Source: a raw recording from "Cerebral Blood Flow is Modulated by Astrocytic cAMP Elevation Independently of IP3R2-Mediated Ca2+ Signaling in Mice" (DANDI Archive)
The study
The authors ask whether a rise in astrocyte cAMP changes the diameter of brain blood vessels, and whether that needs calcium release through the IP3 receptor type 2 (IP3R2). In the test mice, cortical astrocytes carry bPAC, an enzyme that makes cAMP under blue light.

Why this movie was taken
It is one of many recordings, from the control group for the bPAC mice; it was not picked for what it shows. Male, 12 weeks, awake; the file metadata lists an Itpr2 mutant strain, but the caption says only control. Somatosensory cortex from above, one-photon macroscope. Albumin-mScarlet labels plasma, so surface vessels are bright. Left: fluorescence. Right: smoothed change from the first 14 s (mid-grey none, white brighter, black dimmer; ±5.3%). Bright lines along both walls mean widening, dark lines narrowing; one bright and one dark wall is movement. Blue light 14.2 to 15.2 s; its leak can dim all vessels then. 150 frames, 0.6 s apart, 0 to 89.4 s, an excerpt of a longer recording; each averages 3 raw frames. Small sideways shifts were corrected and broad brightness changes divided out, so a uniform change is hidden. Scale not recorded.

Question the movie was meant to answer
Without bPAC, does vessel width or brightness change around or after the light pulse, and if so when and in which vessels?

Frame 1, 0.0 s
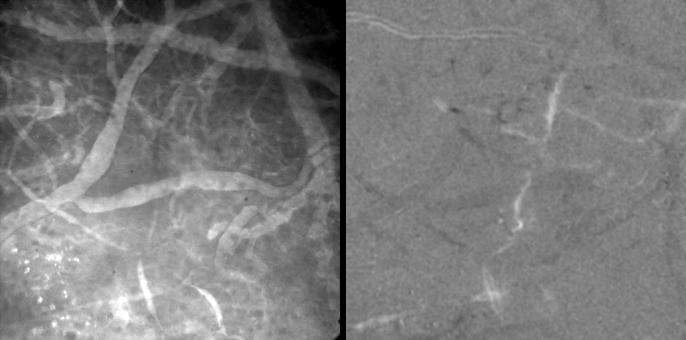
This is the pial network over somatosensory cortex of an awake mouse, seen through albumin-mScarlet in the plasma. Pial arterioles, wrapped in contractile smooth muscle, feed penetrating arterioles and capillaries, and compliant venules and veins drain them. Arteriolar muscle sets the diameter, balancing intrinsic tone and slow vasomotion against signals from neurons, astrocytes and arousal. In bPAC mice, blue light would raise astrocyte cAMP; here, without bPAC, the pulse at 14.2 s tests what light alone does against this background.

Before any light, the bed is perfused and some vessels already differ from their average over the first 14 s. The broad, smoothly merging trunks, probably veins, hold almost steady. The upper crossing vessel is as broad as they are; a bright pair of lines runs along it, but its width is at its average, so plasma streams inside the lumen fit better than dilation. Bright streaks mark a thin branch between the large trunks and a stretch across and below the central one. These could be slightly dilated arterioles, or more plasma in the light path. Below the central trunk, a sharp bright vessel is about a tenth wider than its average. Spontaneous vasomotion or a change in arousal could explain this; the light cannot.

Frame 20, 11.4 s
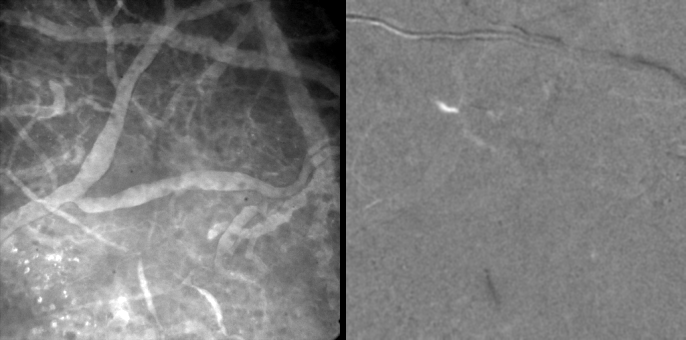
Before any light, the resting bed keeps changing in small local patches while the large trunks hold steady. The thin branch between the trunks loses its early excess signal within seconds. A bright vessel below the central trunk drifts from slightly above to slightly below average and narrows by about a tenth in the first 6 s. That fits mild vasomotion, with falling plasma content also possible in the thin branch.

One short segment of a fine vessel left of centre behaves differently: it flickers dark at 0.6 s, goes dark again from 2.4 to 4.8 s, recovers by 6.0 s, darkens once more at 6.6 to 7.2 s, and is strongly bright from 9.0 s. Red cells exclude labelled albumin, so clusters of cells probably occupied it repeatedly and then gave way to plasma. A brief stall is possible too.

The upper crossing vessel now has adjacent bright and dark lines, with darkening along its far stretch. The lines lie inside a broad lumen whose width hardly changes, so shifting plasma streams explain them best.

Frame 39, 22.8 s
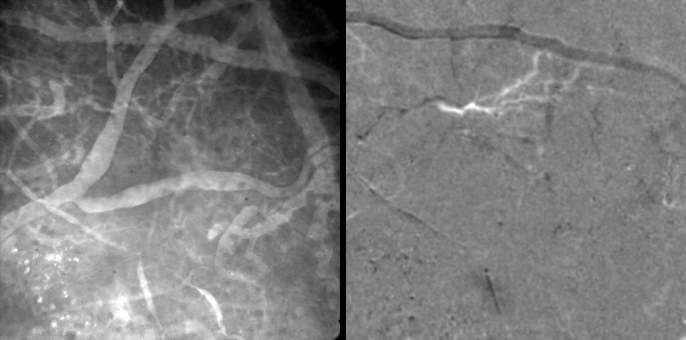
Without bPAC, the pulse coincides with a brief, small widening but leaves no sustained one. The left trunk's upper reach is about 4% wider than baseline at 15.0 s, roughly half of that built up from 12 s, and its tributary about 7% wider; both are back by 16.2 to 16.8 s. Light leak dims lumens at 14.4 to 15.0 s, yet the bright margins outlast it at 15.6 s, and neighbouring vessels do not widen, so leak, drift or defocus cannot explain them. In a second control recording from this mouse an arterial tree widens by about a quarter at 15.6 s and recovers by 18 s. Blue light dilates arterioles in mice without opsins (PMC5290324); a startle or movement could act too, and neither is measured here.

Afterwards, from 16.2 to 21 s, the thin vessel crossing the lower-left trunk, an arching line joining it from the left segment, and the vessel below all darken by turns without clear narrowing, then again at 23.4 s onset levels already reached by 22.8 s. Cell-rich blood fits.

The fine branches at the left segment brighten together at 13.2 s, before the light, turn dark at 21.0 to 21.6 s and are bright again now. Plasma-rich and cell-rich blood probably alternate in them.

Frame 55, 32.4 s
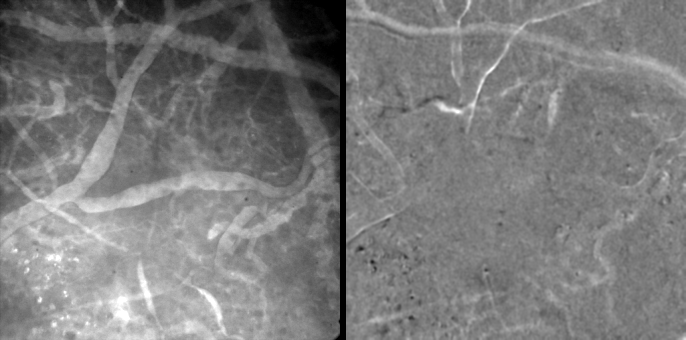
Late in this interval several vessels widen and brighten nearly together, about 17 s after the light. Between 30.6 and 32.4 s the left trunk's upper reach becomes about 6% wider than baseline, mostly at one wall, its tributary about 8% wider with paired bright margins, and a smaller vessel joining the trunk from the left about 7% wider. The upper crossing vessel and vessels at lower right brighten too. Simultaneous widening in connected vessels fits a brief change in tone or venous pressure, perhaps with arousal or movement, though a plasma-rich stream along the trunk's wall may add to the one-sided band. It exceeds the widening during the pulse, so such swings arise long after light; the long delay argues against a direct effect without excluding one.

Until then, the fine network kept swapping plasma-rich paths, while its short left segment stayed bright, so its supply is less alternating than I suggested. Above the central trunk, a faint plasma-rich slug moves toward that segment from 23.4 to 27.0 s. The thin vessel crossing the lower-left trunk darkened intermittently until 31.2 s, at nearly constant width, fitting changing plasma content.

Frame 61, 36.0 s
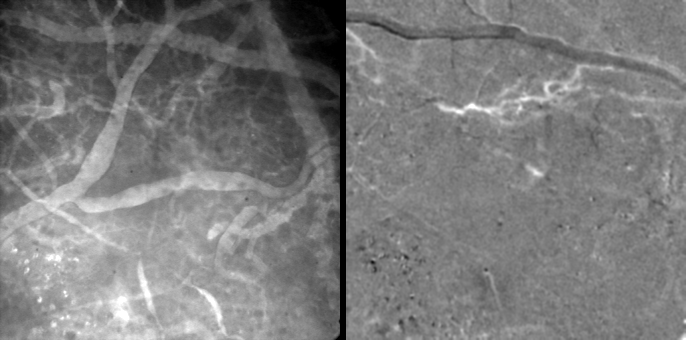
The widening at 32.4 s is short-lived: the left trunk and its tributary narrow back together over about 3 s, close to baseline by 35.4 s. The shared time course keeps one brief change in tone or pressure likely, while the rest of the bed shows shifts of blood content with different timings.

Meanwhile the fine network gains a continuous plasma-rich path. From the persistently bright left segment, it joins up past the trunk through small loops toward the upper crossing vessel by 34.2 s, and is strongest at 36.0 s. Probably plasma skimming at branch points now favours this route; the flow direction is not resolved. The crossing vessel's lumen turns from bright to dark within 0.6 s, partly recovers, then darkens again with bright edges, suggesting alternating cell-rich and plasma-rich streams.

The thin vessel crossing the lower-left trunk darkens at 34.2 s and largely recovers by 34.8 s, too briefly for the vasomotion I proposed. None of this is tied to the light.

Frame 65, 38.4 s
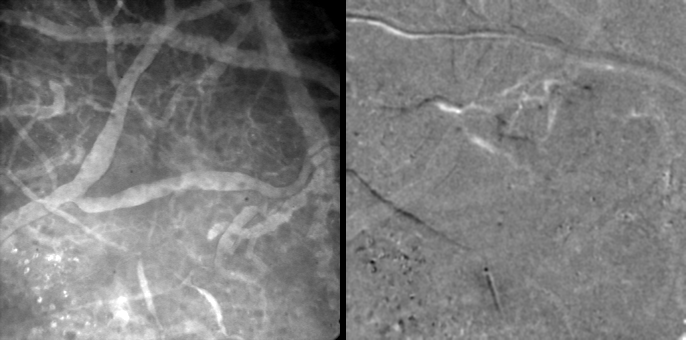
The fine network is losing its continuous plasma-rich route, as cell-rich blood probably replaces plasma branch by branch. The stretch nearest the upper crossing vessel fades most from 37.8 s, and by 38.4 s a side branch below the loop has brightened instead. A dark stream enters beside the persistently bright left segment from 36.6 s, so two unmixed streams probably converge there.

Above the central trunk, a bright patch shifts steadily toward that left segment between 36.6 and 38.4 s. This looks like a slow plasma-rich slug, and gives a likely flow direction for this one vessel.

The thin vessel crossing the lower-left trunk and its likely continuation below darken together within 0.6 s, then stay dark for about 2 s. A shared upstream rise in red-cell content fits the abrupt onset; brief narrowing remains possible. The crossing vessel's dark lumen clears, then gains a bright streak beside a dark one; steady trunk walls favour shifting streams over movement. No width change points back to the light.

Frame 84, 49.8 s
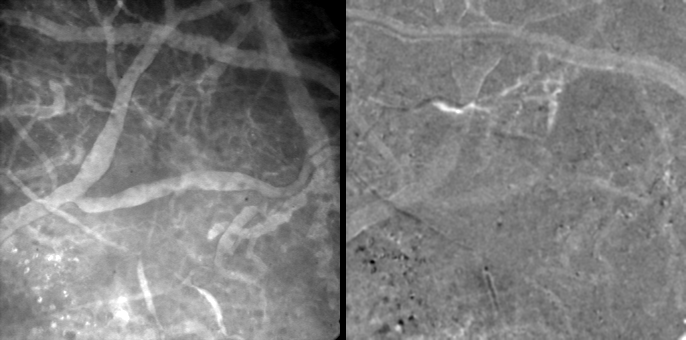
The fine network switches between alternative plasma paths rather than losing its supply, so the breakdown I described at 38.4 s was only brief. A continuous path from the left segment to the upper crossing vessel is back by 40.2 s, weakens by 44.4 s, shifts to the lower loops at 46.2 s and rejoins at 48.0 s. The left segment stays bright throughout, so the switching probably happens at the branch points beyond it. The plasma slug above the central trunk shrinks to a faint remnant just below that segment by 40.2 s, which supports flow toward it.

The large trunks' lumens look faintly brighter, but this is a slow, even drift that has been building since soon after 15 s, without change in width. Bleaching of the background can produce it, so it need not mean more plasma. The upper crossing vessel brightens more than this by 49.8 s, probably with plasma.

The thin vessel crossing the lower-left trunk clears by 42.0 s and darkens again by 48.0 s. Its likely continuation has dark margins around a paler core, yet its width is unchanged, so changing cell content fits better than narrowing.

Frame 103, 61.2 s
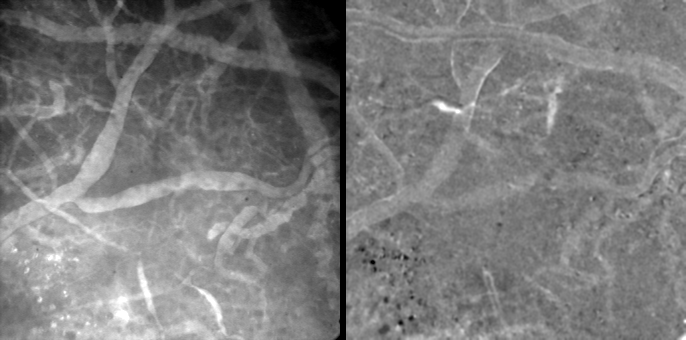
The fine network is probably draining into the upper crossing vessel by two alternating routes. The direct upper branch is plasma-rich until 53.4 s, the lower loops take over at 55.2 s, both fade by 57.6 s, return together at 59.4 s and weaken again by 61.2 s. At 55.2 and 59.4 s, when the loops are plasma-rich, a bright stream hugs the crossing vessel's near wall just beyond their junction, while the short vessel below the loops dims. Such an unmixed stream suggests inflow from a tributary, so this crossing vessel is more likely a vein than the arteriole I first suggested.

The left trunk's upper reach widens by about 5% from 58.8 to 61.8 s, and its tributary by about 5%, a smaller repeat of the swing at 32.4 s. No light precedes it by less than 43 s, so spontaneous change in tone or pressure is likely.

The thin vessel crossing the lower-left trunk darkens near 53.4 s and again, most strongly, at 60.0 s, then clears by 61.2 s. Its likely continuation switches from dark to bright margins between 59.4 and 61.2 s without a change in width, so returning plasma explains it better than relaxation.

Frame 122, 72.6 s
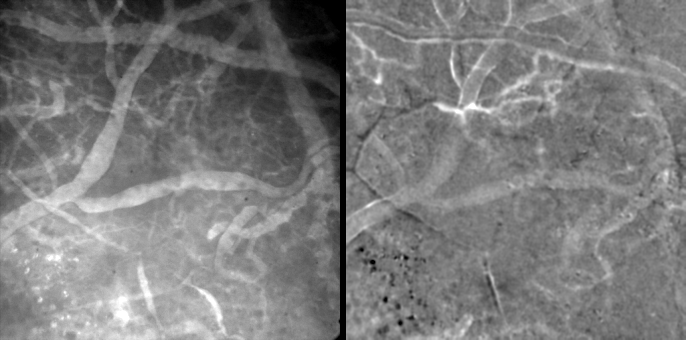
The left trunk and its tributary dilate at the end of this interval, the largest such swing so far. From 69.6 s the trunk's upper reach widens, reaching about 9% above baseline at 72.0 s with both walls moving outward, and the tributary reaches about 14% at 71.4 s; both are already narrowing by 72.6 s. Fine vessels at upper left and lower right brighten too. The thin vessel crossing the lower-left trunk and thin vessels arching toward the left segment meanwhile darken, which argues against a general rise in plasma; arteriolar narrowing is possible there, but so is cell-rich blood.

Until then the fine network keeps alternating: the direct upper branch is plasma-rich at 63.0 s, the lower loops at 64.8 and 67.2 s, the upper branch again at 70.8 s, and both at 72.6 s. The loops again coincide with a bright stream along the crossing vessel's near wall, supporting inflow there.

The likely continuation below repeatedly switches between a pale and dark core at nearly constant width, so red-cell content explains it. The left trunk's opposing bright and dark walls at 63.0 to 64.8 s indicate movement. Nothing here ties to the light.

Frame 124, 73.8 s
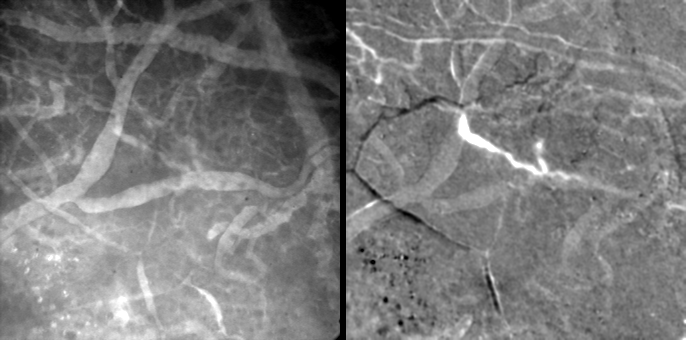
The slow, barely visible vessel above the central trunk rapidly fills with plasma, the largest local change so far. At 73.2 s a short bright stretch leaves the left segment while a separate spot brightens farther along. By 73.8 s they join in a continuous vessel, now visible in the raw fluorescence too, with the spot at the end of a side branch. The filling front runs away from the left segment, opposite to the slugs seen earlier in this vessel and about five times faster, so its flow has probably reversed, with blood perhaps entering from both ends. A narrow or partly collapsed vein opening under raised pressure would fit, though plasma replacing packed red cells is possible.

Meanwhile the loops and direct branch lose plasma, suggesting diversion from that route. The arching vessel and the thin vessel crossing the lower-left trunk darken as one continuous line, fitting upstream narrowing or cell-rich blood. Movement or arousal could raise venous pressure and constrict arteries together, but neither is measured. This follows straight after the left trunk's widest moment, and 59 s after the pulse, so a direct light effect is unlikely.

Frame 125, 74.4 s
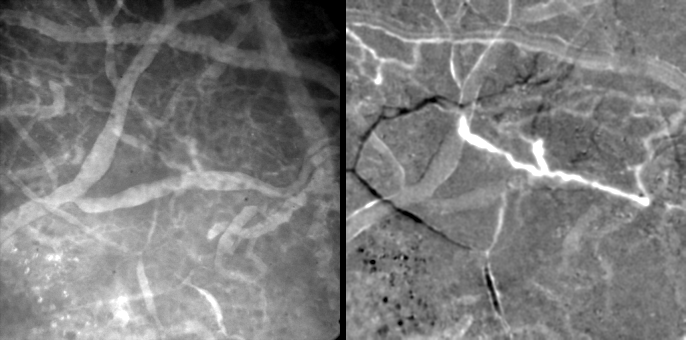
The newly filled vessel gains a long distal stretch within 0.6 s. A diffuse trace at 73.8 s is now a sharp, strongly plasma-filled lumen ending in a blunt tip, where it probably dives or meets another vessel. A fine branch from that tip and small branches at the thickened side branch brighten too, so plasma is either spilling into them or arriving through them. The sequence favours spread away from the left segment.

A second vessel opens at the same time: the thin stretch below the central trunk, inconspicuous until 73.2 s, is suddenly wider and several times stronger, and its continuation is broadening too. Opening in two separate vessels fits a shared pressure change better than a passing plasma slug.

The far half of the first vessel lies over the central trunk without following its walls, so it may belong to the dura rather than the pial network I assumed.

The dark arching line deepens and now appears to continue past the left trunk as dark branches. That tree-like pattern strengthens shared arterial narrowing, although cell-rich blood could follow the same route. In awake mice most dural vessels narrow during locomotion, while a few dilate and pial vessels all dilate (PMC4181491); movement is unmeasured here.

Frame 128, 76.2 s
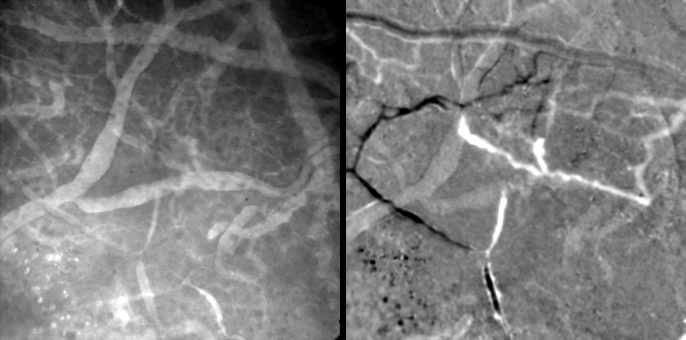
The newly filled vessel stays plasma-filled for a further 1.8 s, which supports an opened lumen over a passing slug, although its far half thins slightly. Beyond it, the fine loops toward the far right regain plasma by 75.0 s, and the branch from its tip becomes broader by 76.2 s, so this region now probably shares a plasma-rich supply; which end feeds it is unresolved.

Below the central trunk, a true dilation is under way: the thin vessel is now more than half again as wide as before 73 s, and its continuation has broadened by a quarter or more, with a dark core between bright margins. The margins are the moved walls and the core is probably cell-rich blood; a bright neighbour of similar size keeps its width, so defocus is excluded.

The upper crossing vessel switches from bright to dark after 75.0 s, with the darkening reaching its far stretch last, suggesting cell-rich blood travelling rightward. A thin dark branch joins its near wall by 76.2 s and continues as a dark stream, so part of the dark "tree" is more likely a venous tributary carrying red cells. The arching line itself loses over a third of its contrast and looks slightly slimmer, so arteriolar narrowing remains possible there.

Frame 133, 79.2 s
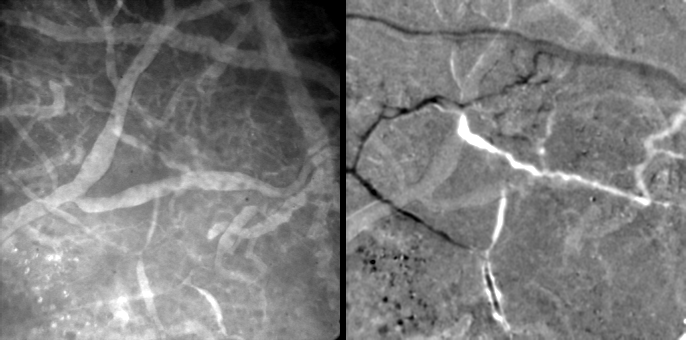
The opened vessel keeps its main channel but loses its side branch, so plasma is probably now directed along the main path. The thickened branch end stays full until 78.0 s, shrinks at 78.6 s and is nearly gone by 79.2 s, while the main channel remains strong and looks fuller around the branch point. The dark line above the side branch clears at the same time, leaving a thin plasma-bright one. The two are therefore probably continuous, with the bulb marking where plasma met cell-rich blood, although closure of the branch is possible. Beyond the tip, another short outlet fills by 79.2 s, favouring onward flow, but the feeding end remains unresolved.

Fine upper-left branches lose plasma within 0.6 s after 78.0 s, just as narrow streaks appear along and beside the left trunk's upper reach. In the same step the lower continuation's dark core pales, fitting a return of plasma, while its walls stay fully spread, so this dilation is now at its widest. The arching line stays dark but weakens slightly, perhaps early relaxation of narrowing. Some 64 s after the pulse, nothing points to light.

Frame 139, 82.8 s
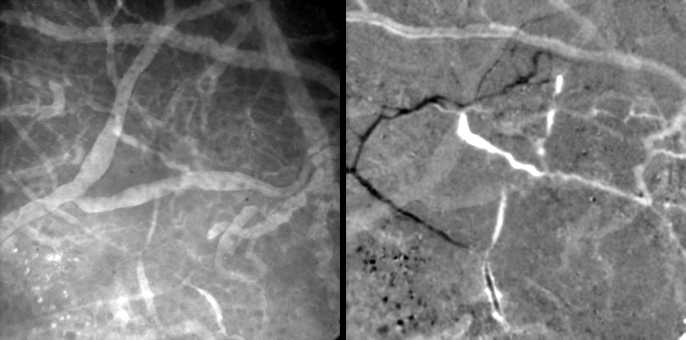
The opened vessel's far half fades while plasma builds in a different stretch, farther out along its side branch. From 79.8 s a thick bright segment forms midway along that branch and lengthens, and from 81.6 s a second spot appears farther out, growing into its own segment by 82.8 s. The short link between the bulb and the main channel stays faint, so this plasma has probably not come through that junction. The gaps persist, so this resembles segments of a narrow lumen opening in turn, though plasma plugs between packed red cells could look similar. The main channel's far half weakens mostly after 81.0 s while its near part stays full. Fine loops beyond the side branch gain plasma at 82.2 to 82.8 s, and could be its outlets or its supply.

Below the central trunk, the dilated vessel and its continuation stay wide. The upper crossing vessel turns from dark to bright by 80.4 s, far stretch last, again supporting rightward flow. The arching line stays dark, so whatever sustains it, narrowing or red cells, outlasts that passage. Nothing points to the light.

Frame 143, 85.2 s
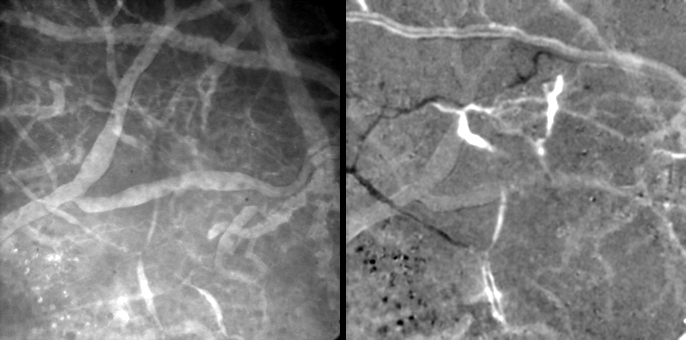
The opened vessel is being flushed by darker, probably cell-rich blood as its ordinary flow resumes. Its far stretch is nearly lost by 84.0 s, then a sharp front sweeps through the main channel toward the left segment, leaving only a stub by 85.2 s in the raw fluorescence too. The front runs in the same direction as the slugs seen before the vessel filled, and only a little faster, so the reversed flow of 73.2 s has probably turned back. Collapse of a lumen no longer held open by pressure would also empty the last part first, and may contribute.

The side branch fills instead: its separate segments merge, then lengthen toward the bulb. It therefore probably has another supply. Fine loops from the left segment brighten from 84.0 s and reach the branch by two routes at 85.2 s, making them a plausible feed.

The arching line and its dark branches keep fading, faster after 84.0 s, fitting relaxation after narrowing or passing red cells. The dilated vessel below the central trunk narrows only slowly. Coming 70 s after the pulse, light is an unlikely cause.

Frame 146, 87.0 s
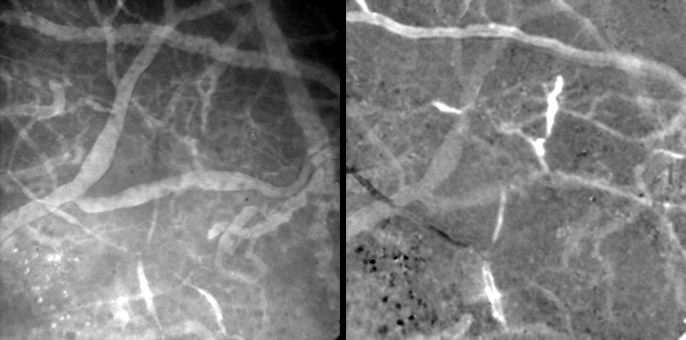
The opened vessel finishes emptying as its resumed flow carries the last plasma out. The stub shrinks toward the left segment by 86.4 s, then the stretch joining that segment to the fine loops fades by 87.0 s, leaving only the segment's outer half bright. A brief dark streak just beyond the retreating tip at 85.8 s favours red cells following the plasma, though partial collapse remains possible.

The side branch stays full although its upper connecting loop fades first, so that loop cannot be its only feed, as I had suggested. The lower loops and the bulb at its near end brighten instead, as do the outlet below and a vessel leading off beside the central trunk. Plasma may be held in the branch or exchanged through these links.

The arching line is nearly clear by 87.0 s while the thin vessel crossing the lower-left trunk stays dark, although it is no longer narrow. This separate recovery weakens my case for one shared upstream narrowing and makes red-cell content likelier there. The crossing vessel brightens across its lumen, probably with more plasma. Nothing ties this to the light.

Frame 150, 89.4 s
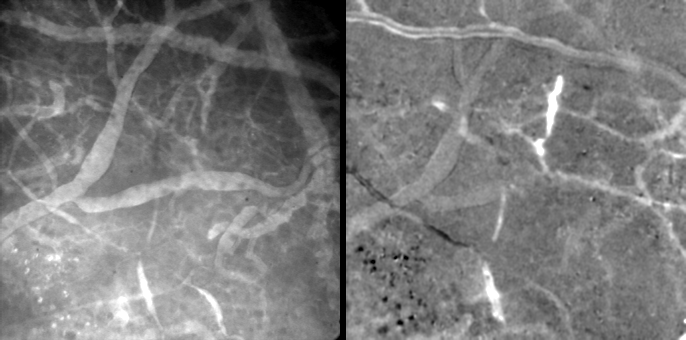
The left segment, plasma-rich for most of the recording, is now refilling with red cells or narrowing. It thins by 88.8 s and shrinks to an outer remnant by 89.4 s. In the near stretch of the emptied vessel, a new faint plasma packet appears at 87.6 to 88.2 s and drifts toward the left segment by 88.8 s, then dims. This vessel is therefore still open to blood and flowing in its original direction, which argues against lasting collapse.

The side branch and its bulb barely change, although the segment and the upper right loops fade. That weakens the case for supply from the left segment, and fits plasma held in an open lumen or fed through the lower links.

The upper crossing vessel's lumen dims between bright edges, its far stretch last, again fitting cell-rich blood moving rightward. Below the central trunk, the continuation's dark core refills evenly with plasma while its lumen remains well above its starting width, and the thin vessel crossing the lower-left trunk stays dark without being narrow.

The excerpt thus ends with plasma still being redistributed and one dilation only partly reversed, too late to tie to light; a uniform brightness change would be hidden.

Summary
Albumin-mScarlet marks plasma and red cells exclude it, so a vessel's signal can change through width or through its mix of plasma and cells. In this control mouse fine vessels exchanged plasma-rich and cell-rich blood throughout. They formed a continuous path at 36.0 s and alternated routes until 72.6 s, probably draining into the upper crossing vessel, which is likely a vein. The left trunk's upper reach and its tributary widened together briefly at 15.0, 32.4, 59 to 62 and 70 to 72.6 s. Slow, even brightening of the trunks may be bleaching.

The largest event began at 73.2 s. A vessel above the central trunk, until then flowing slowly toward the left segment, filled with plasma in the opposite direction within about 1 s, stayed full past 83 s, and was flushed in its original direction by 87.0 s. From 73.8 s a thin vessel below that trunk opened and its continuation widened by about 40% by 79.2 s, still about 30% wide at the end. A dark arching line, from narrowing or red cells, accompanied this and was nearly clear by 87.0 s.

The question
Largely answered for this trial. The left trunk's upper reach was about 4% and its tributary about 7% wider than baseline at 15.0 s, back by 16.2 to 16.8 s. Leak dims lumens at 14.4 to 15.0 s but does not explain margins lasting to 15.6 s. Part of the trunk's rise began at 12 s, and larger swings (6 to 9%, tributary 8 to 14%) came without light, so chance is possible. Yet another control recording from this mouse shows an arterial tree widening by about a quarter at 15.6 s, a control from another mouse widens by about a sixth at 17.4 s, and two others show no clear change. Blue light can dilate arterioles without opsins (PMC5290324); startle is another explanation. No sustained change followed. Thin vessels darkened from 16.2 s without clear narrowing, as they did repeatedly later. The opening at 73.2 s came 59 s after the pulse. Uniform brightness changes are hidden.

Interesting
1. A vessel filled against its usual flow in about 1 s and was flushed 10 s later, while another dilated. A shared rise in venous pressure, perhaps in dural veins, could reverse flow and open them. Confident in the reversal, low in dural identity. Test with labelled red cells, depth-resolved two-photon imaging and locomotion or venous-pressure recording.

2. The small widening at the pulse warns that light or startle alone may move vessels in controls. Moderate confidence. Test with repeated trials, sham light and pupil or movement tracking.

3. The arching line darkened as the vessels opened. Arterial narrowing or a shared column of red cells could explain this; its lower part stayed dark at 89.4 s without being narrow, so one shared narrowing is doubtful. Low confidence. Test with a smooth-muscle label and red-cell imaging.

